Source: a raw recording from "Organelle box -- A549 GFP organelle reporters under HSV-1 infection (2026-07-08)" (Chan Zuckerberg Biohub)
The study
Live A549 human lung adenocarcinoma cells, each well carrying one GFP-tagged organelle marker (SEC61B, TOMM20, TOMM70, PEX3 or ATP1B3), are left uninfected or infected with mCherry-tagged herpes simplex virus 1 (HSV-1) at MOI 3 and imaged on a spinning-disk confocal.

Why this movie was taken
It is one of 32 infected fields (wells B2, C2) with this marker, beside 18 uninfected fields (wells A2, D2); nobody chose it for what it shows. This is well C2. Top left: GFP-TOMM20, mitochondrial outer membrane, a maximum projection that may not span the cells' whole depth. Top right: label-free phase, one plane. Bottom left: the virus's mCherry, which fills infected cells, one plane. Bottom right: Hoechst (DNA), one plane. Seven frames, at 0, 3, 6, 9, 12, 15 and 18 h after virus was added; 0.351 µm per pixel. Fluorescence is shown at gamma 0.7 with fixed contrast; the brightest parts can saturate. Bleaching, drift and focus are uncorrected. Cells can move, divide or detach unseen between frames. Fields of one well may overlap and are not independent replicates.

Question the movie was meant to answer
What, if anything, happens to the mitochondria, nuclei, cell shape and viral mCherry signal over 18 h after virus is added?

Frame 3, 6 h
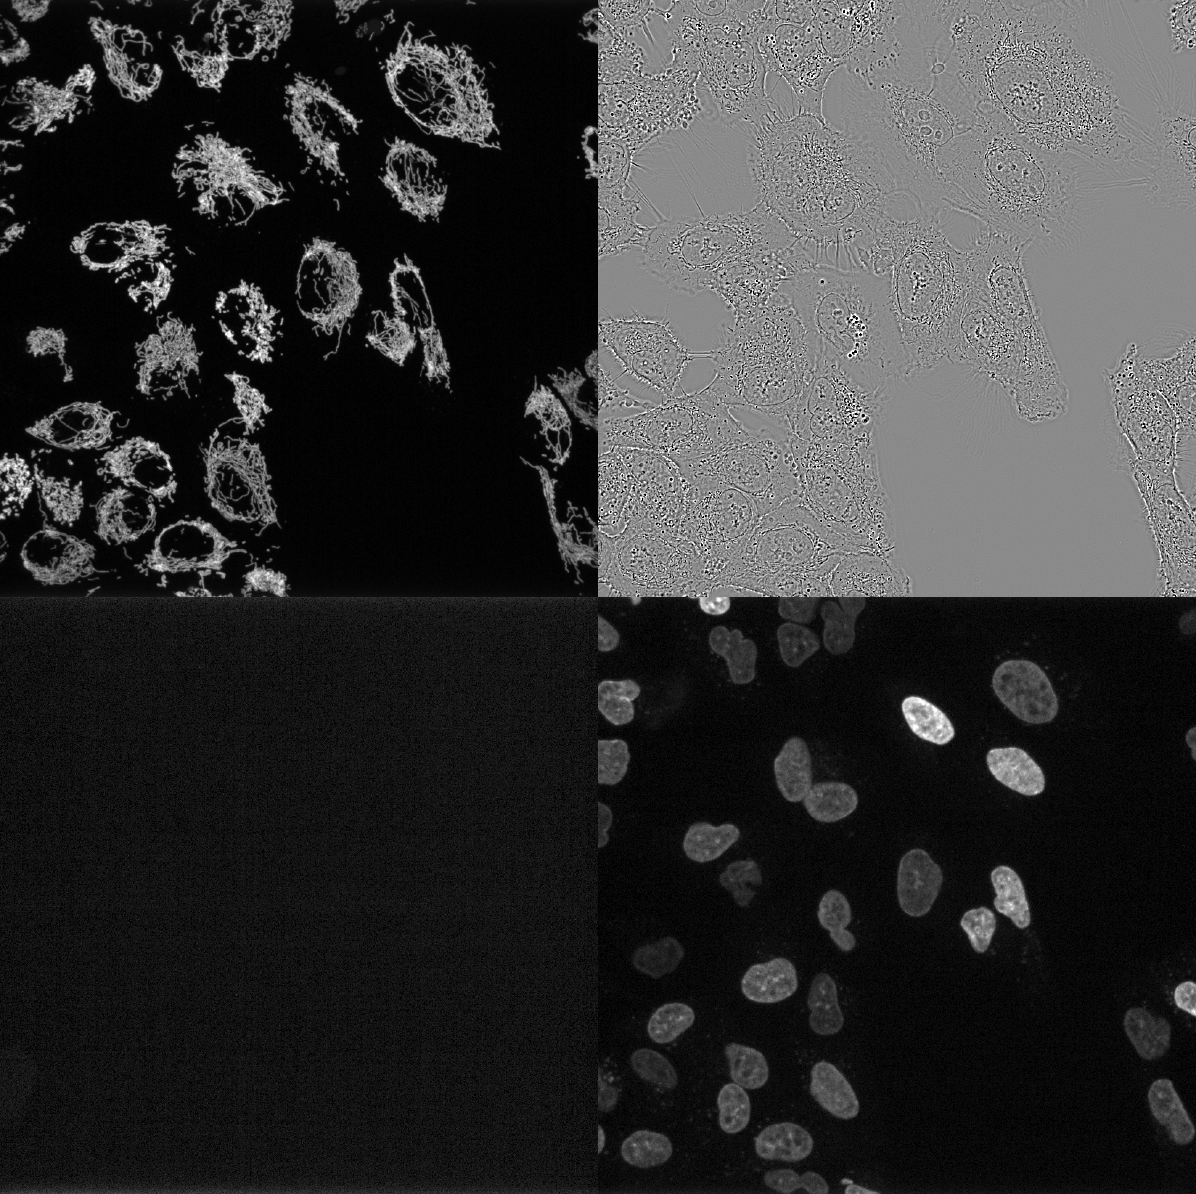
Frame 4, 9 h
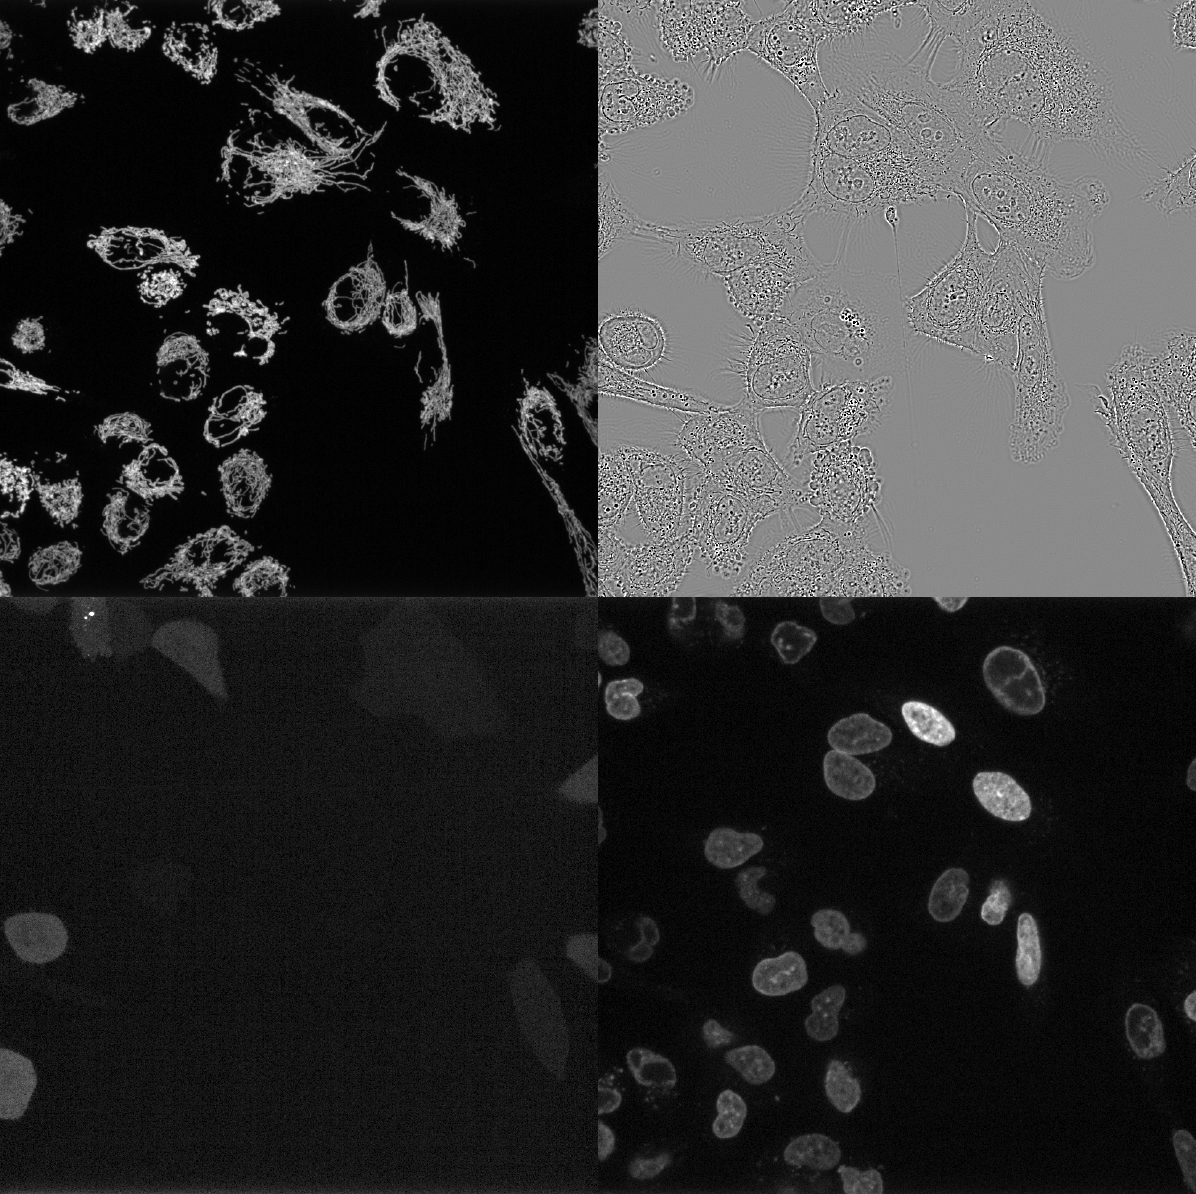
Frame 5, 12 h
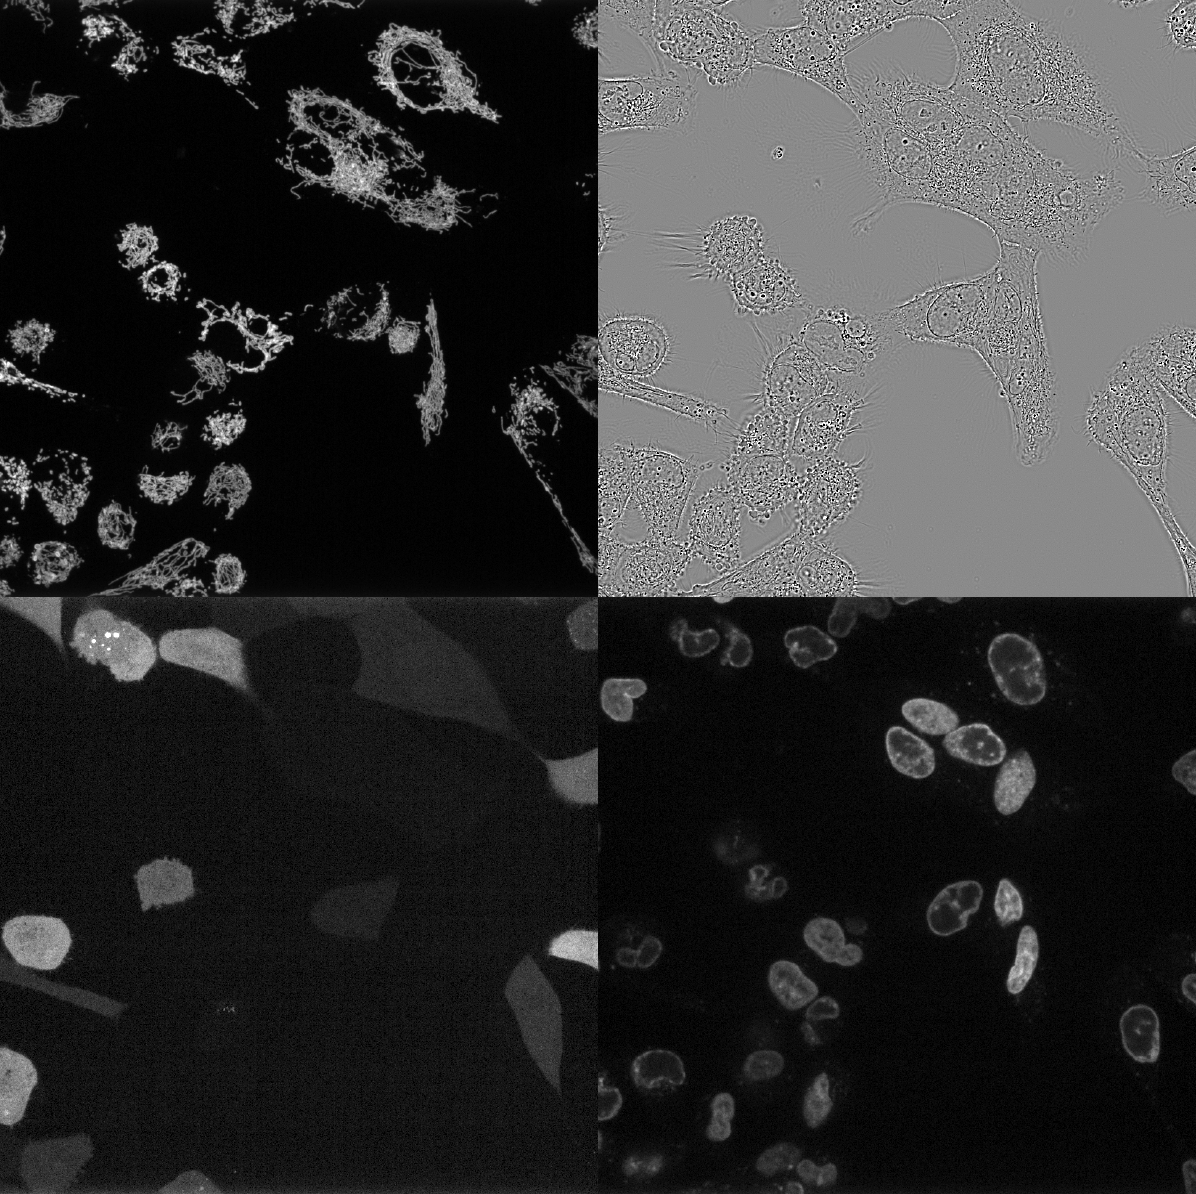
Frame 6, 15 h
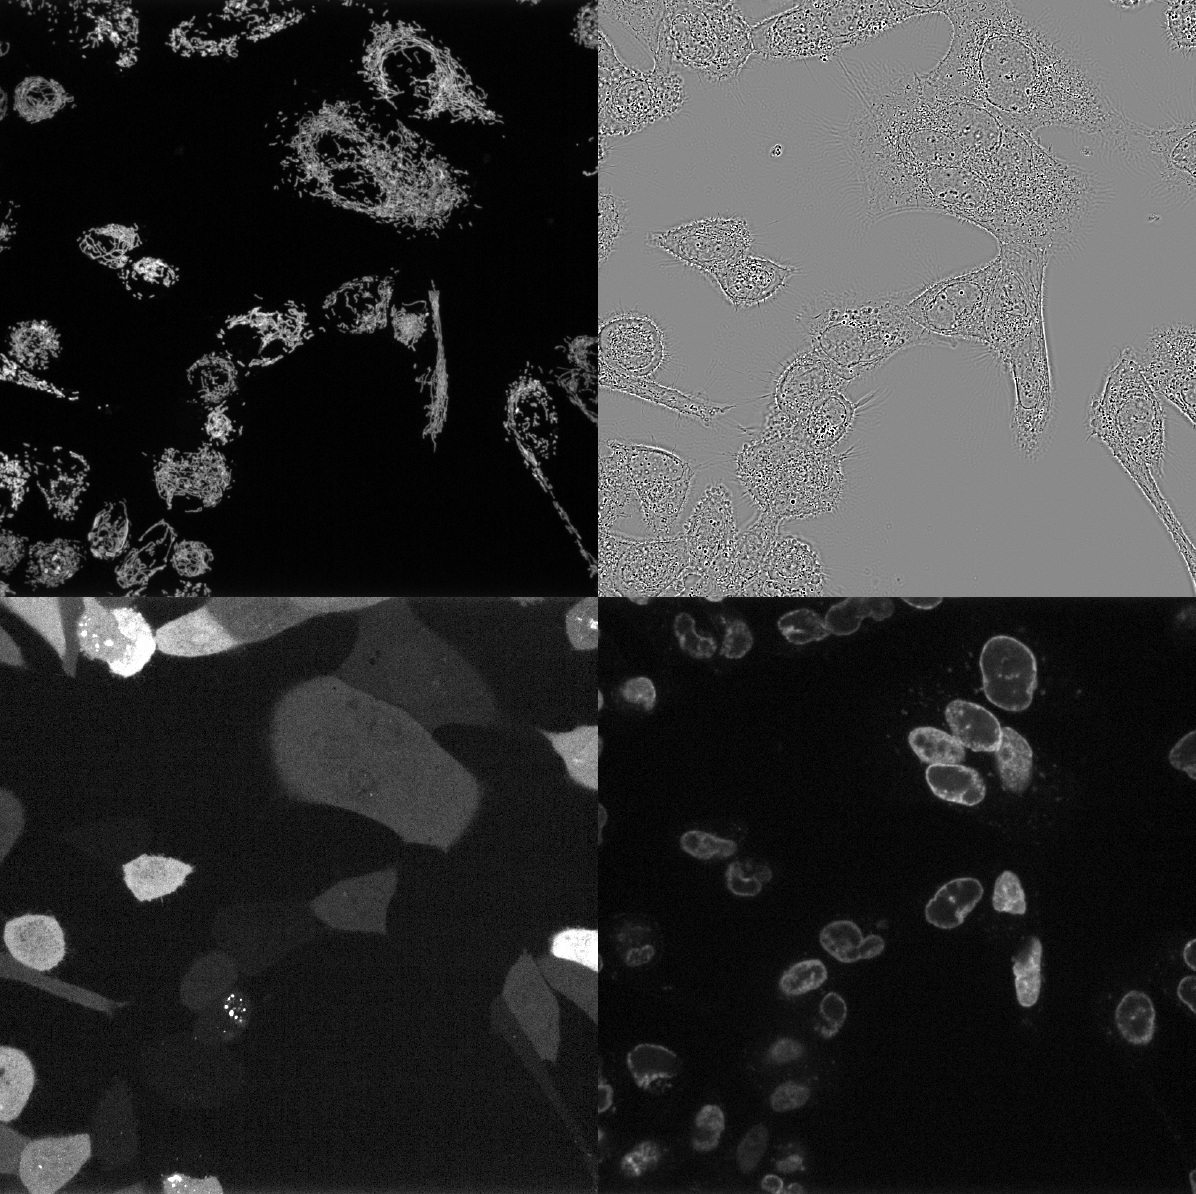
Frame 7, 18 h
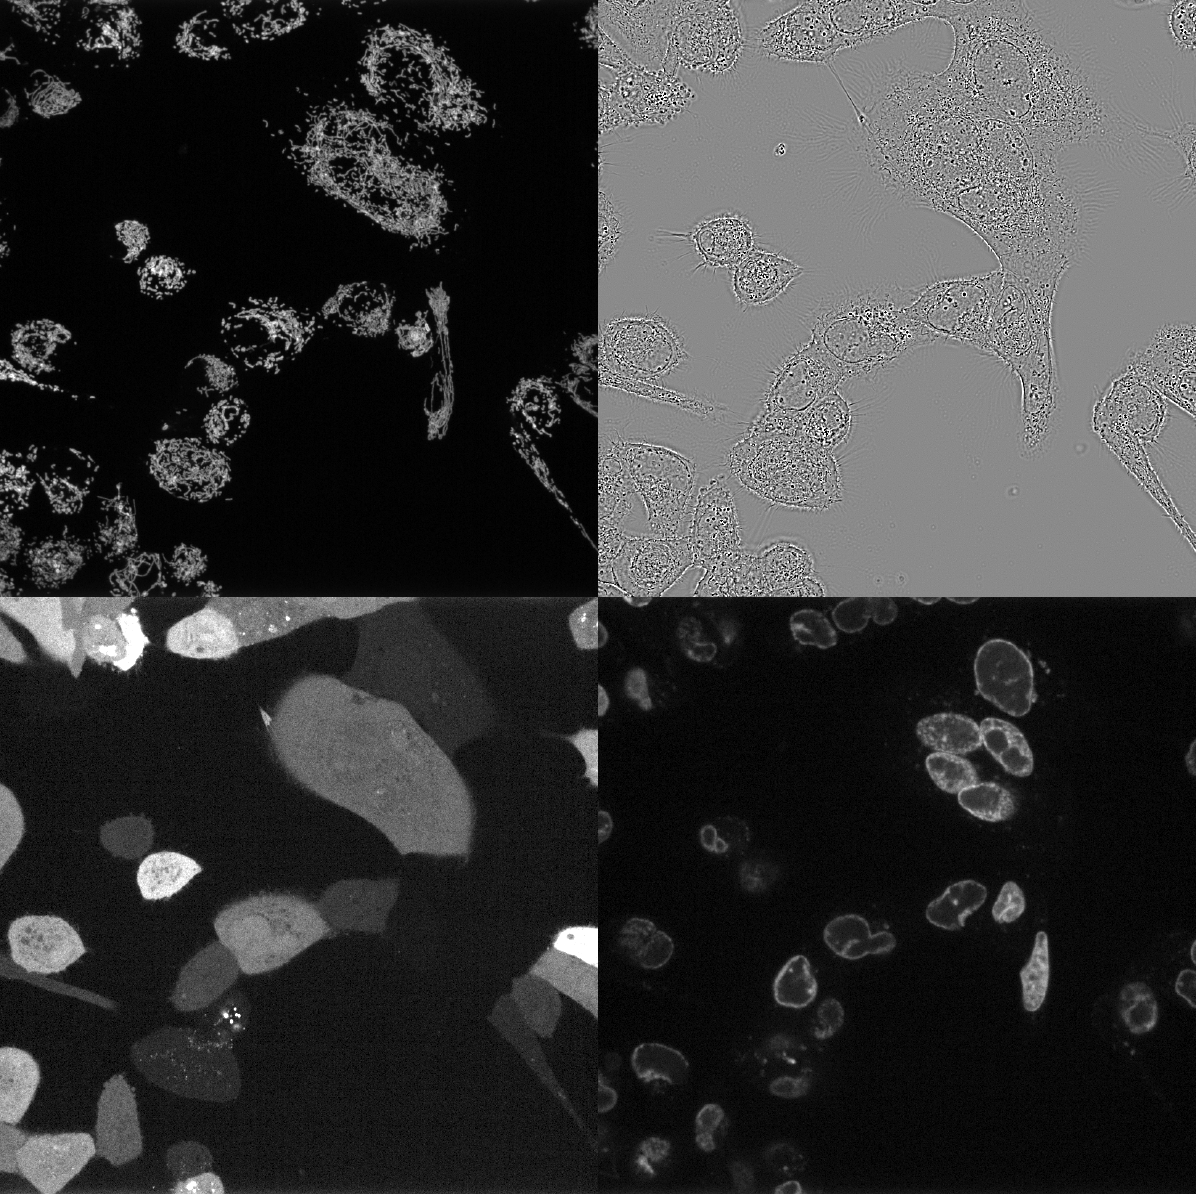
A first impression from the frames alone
Probable shared cytoplasm across four nuclei, with mCherry rising as one compartment. Seen: at 9 h the four nuclei go with three separate TOMM20 networks. At 12 h one faint mCherry level spans all four without an internal border. At 15 and 18 h it brightens evenly inside one smooth outline and the mitochondria intermingle. Four adjoining cells rarely keep the same reporter level in a field where onset and rate vary so widely. Known: HSV-1 glycoproteins can drive cell fusion. Inference: fusion between 9 and 12 h, at very low reporter expression, probably including one older binucleate cell. Early fusion would mean the reporter level no longer measures one cell's infection.

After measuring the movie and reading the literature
Herpes-infected cells appear to fuse around reporter onset
In one group of three neighbouring lung cells holding four nuclei, the cells apparently merged into one between 9 and 12 hours after herpes virus was added, at about the time the viral red signal became detectable; the red signal then rose across the whole body, and the DNA dye, very unequal among the nuclei before, became nearly equal.

First, what was not tested: there is no membrane marker, no bleaching, no fusion-null virus and no sampling finer than 3 h. Cytoplasmic continuity is therefore inferred, viral cause is untested, and the order of fusion and reporter onset is known only to 3 h.

Herpes simplex virus places fusion proteins on infected cells, and some strains or mutants join neighbours into multinucleate bodies. The reader proposed this for four nuclei in this field; the pixels support it for this one body.

At 9 h the four nuclei belong to three mitochondrial networks; the left network has two nuclei and was probably an older binucleate cell. No mCherry is measurable. At 12 h a faint level lies above the outside in 6 of 6 edge pairs, but the right-hand background is nearly as high and the upper edge is unclear. The case rests on later frames: at 15 and 18 h one outline reads 142 and 270 over about 30, with spatial CV 0.140 then 0.057, while six other cells span about 97 to 629 at 18 h. Mitochondria form one tangle and phase shows no clear border. The GFP projection could merge overlapping cells, but the mCherry and Hoechst are single planes and show no overlap step.

Hoechst spread among the four nuclei falls from CV 0.61 to 0.11; the dim ones rise and the bright ones fall. Two of 2 unfused bright neighbours change little. But the summed signal drops 28%, 2 of 33 control nuclei rise as much, and bright nuclei in C_2_5 dim without visible fusion. This is support, not proof of dye exchange.

Two more events occur in B_2_11: in all, 3 events in 2 of 4 infected fields, and none in 2 control fields. B_2_0 is ambiguous and C_2_5 negative. That is too few for a rate, and spontaneous fusion is not excluded.

The record has no paper and names no strain. HSV-1 fusion is well described: rare with wild type, frequent with gB or gK mutants or salubrinal. The nearest paper opened shows gK mutants fusing co-infected neighbours on entry. What remains new is a live A549 case around reporter onset. Two nuclei without a chromatin rim at 9 h gained one by 18 h, while 2 of 2 unfused bright neighbours did not; those neighbours lagged from the start, so infection carried by fusion is only a possibility.

Practical lesson, for fields like these: check for fusion before assigning mCherry to one cell.

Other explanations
1. Adjacent separate cells with coincidentally equal mCherry: about 4%. For: cells touch; no membrane marker. Against: no internal step at 15 and 18 h while neighbours differ several-fold; mitochondria intermingle; Hoechst converges.
2. Overlap, or projection: about 3%. GFP is a maximum projection, so overlapping cells could look like one network. Against: mCherry and Hoechst are single planes, and overlap should leave mCherry steps; four nuclei lie side by side.
3. Failed cytokinesis or ordinary multinucleate A549 cells: about 2% for the whole body, likely for the left pair. For: binucleate-looking cells occur in controls. Against: three separate networks at 9 h; no mitosis seen (3 h gaps).
4. Spontaneous fusion unrelated to virus: about 3 to 10%; cannot be excluded with 2 control fields. Against: 0 events in 2 denser controls, 3 events in 4 infected fields.
5. Hoechst convergence from focus, infection-related dimming or nuclear shape instead of exchange: about 35%. For: one plane; total signal falls; bright nuclei in C_2_5 dim without visible fusion. Against: the dim pair rises about 40-50%, and 2 of 2 unfused bright neighbours do not fall. The fusion reading does not rest on this.

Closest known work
Nearest: PMC12499918 (passages opened). gK mutants at high MOI fuse neighbouring co-infected Vero cells on entry, without genome replication; it also discusses fusion of infected with uninfected cells. Same: HSV-1 fusion independent of late infection. Differs: evolved mutants, Vero; no live reporter pooling in the passages read.
PMC5962101 (passages opened): fusion is rare with wild-type HSV-1; salubrinal or syn mutations (gB, gK, UL20, UL24) cause it, scored at 12-24 h in Vero. gB-syn prefers uninfected neighbours, gK-syn infected ones. Same: timing. Differs: fixed or flow readouts.
PMC10675736 (passages opened): two clinical HSV-1 strains differ in syncytium formation, Vero, 24 h, fixed.
PMC11166935 (passages opened): live SARS-CoV-2 syncytia from about 10 h with nuclei clustering. Differs: other virus.
PMC13556964 (passages opened): review; syncytial HSV-1 fuses with adjacent uninfected cells.
PMC7948757 (opened, no match for fusion terms).
PMC5671993 (listing only): onset of HSV-1 gene expression varies by more than 3 h between cells.
Left as new: only a live A549 case in which three networks become one around reporter onset, with Hoechst convergence. Searches were of openly licensed papers only.

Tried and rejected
- Counting nuclei with two or more near neighbours as an automatic syncytium score: went against use. Controls score 14 and 17 at 18 h; infected fields 4, 0, 0, 4.
- Automatic nucleus tracking as a null for Hoechst exchange: weak. Only 25 infected tracks over 9-12 h, including this body's two bright nuclei by position; 2 of 33 control nuclei rise 1.35-fold or more, and single control ratios reach 1.64 at 12-15 h.
- 12 h mCherry alone as proof: rejected.
- B_2_0 multinucleate bodies: not counted.
- Bright-nucleus dimming as a mark of fusion: rejected, since it also occurs in C_2_5 without visible fusion.
- Saturation: not an issue in this body (270 of 1000 linear units).

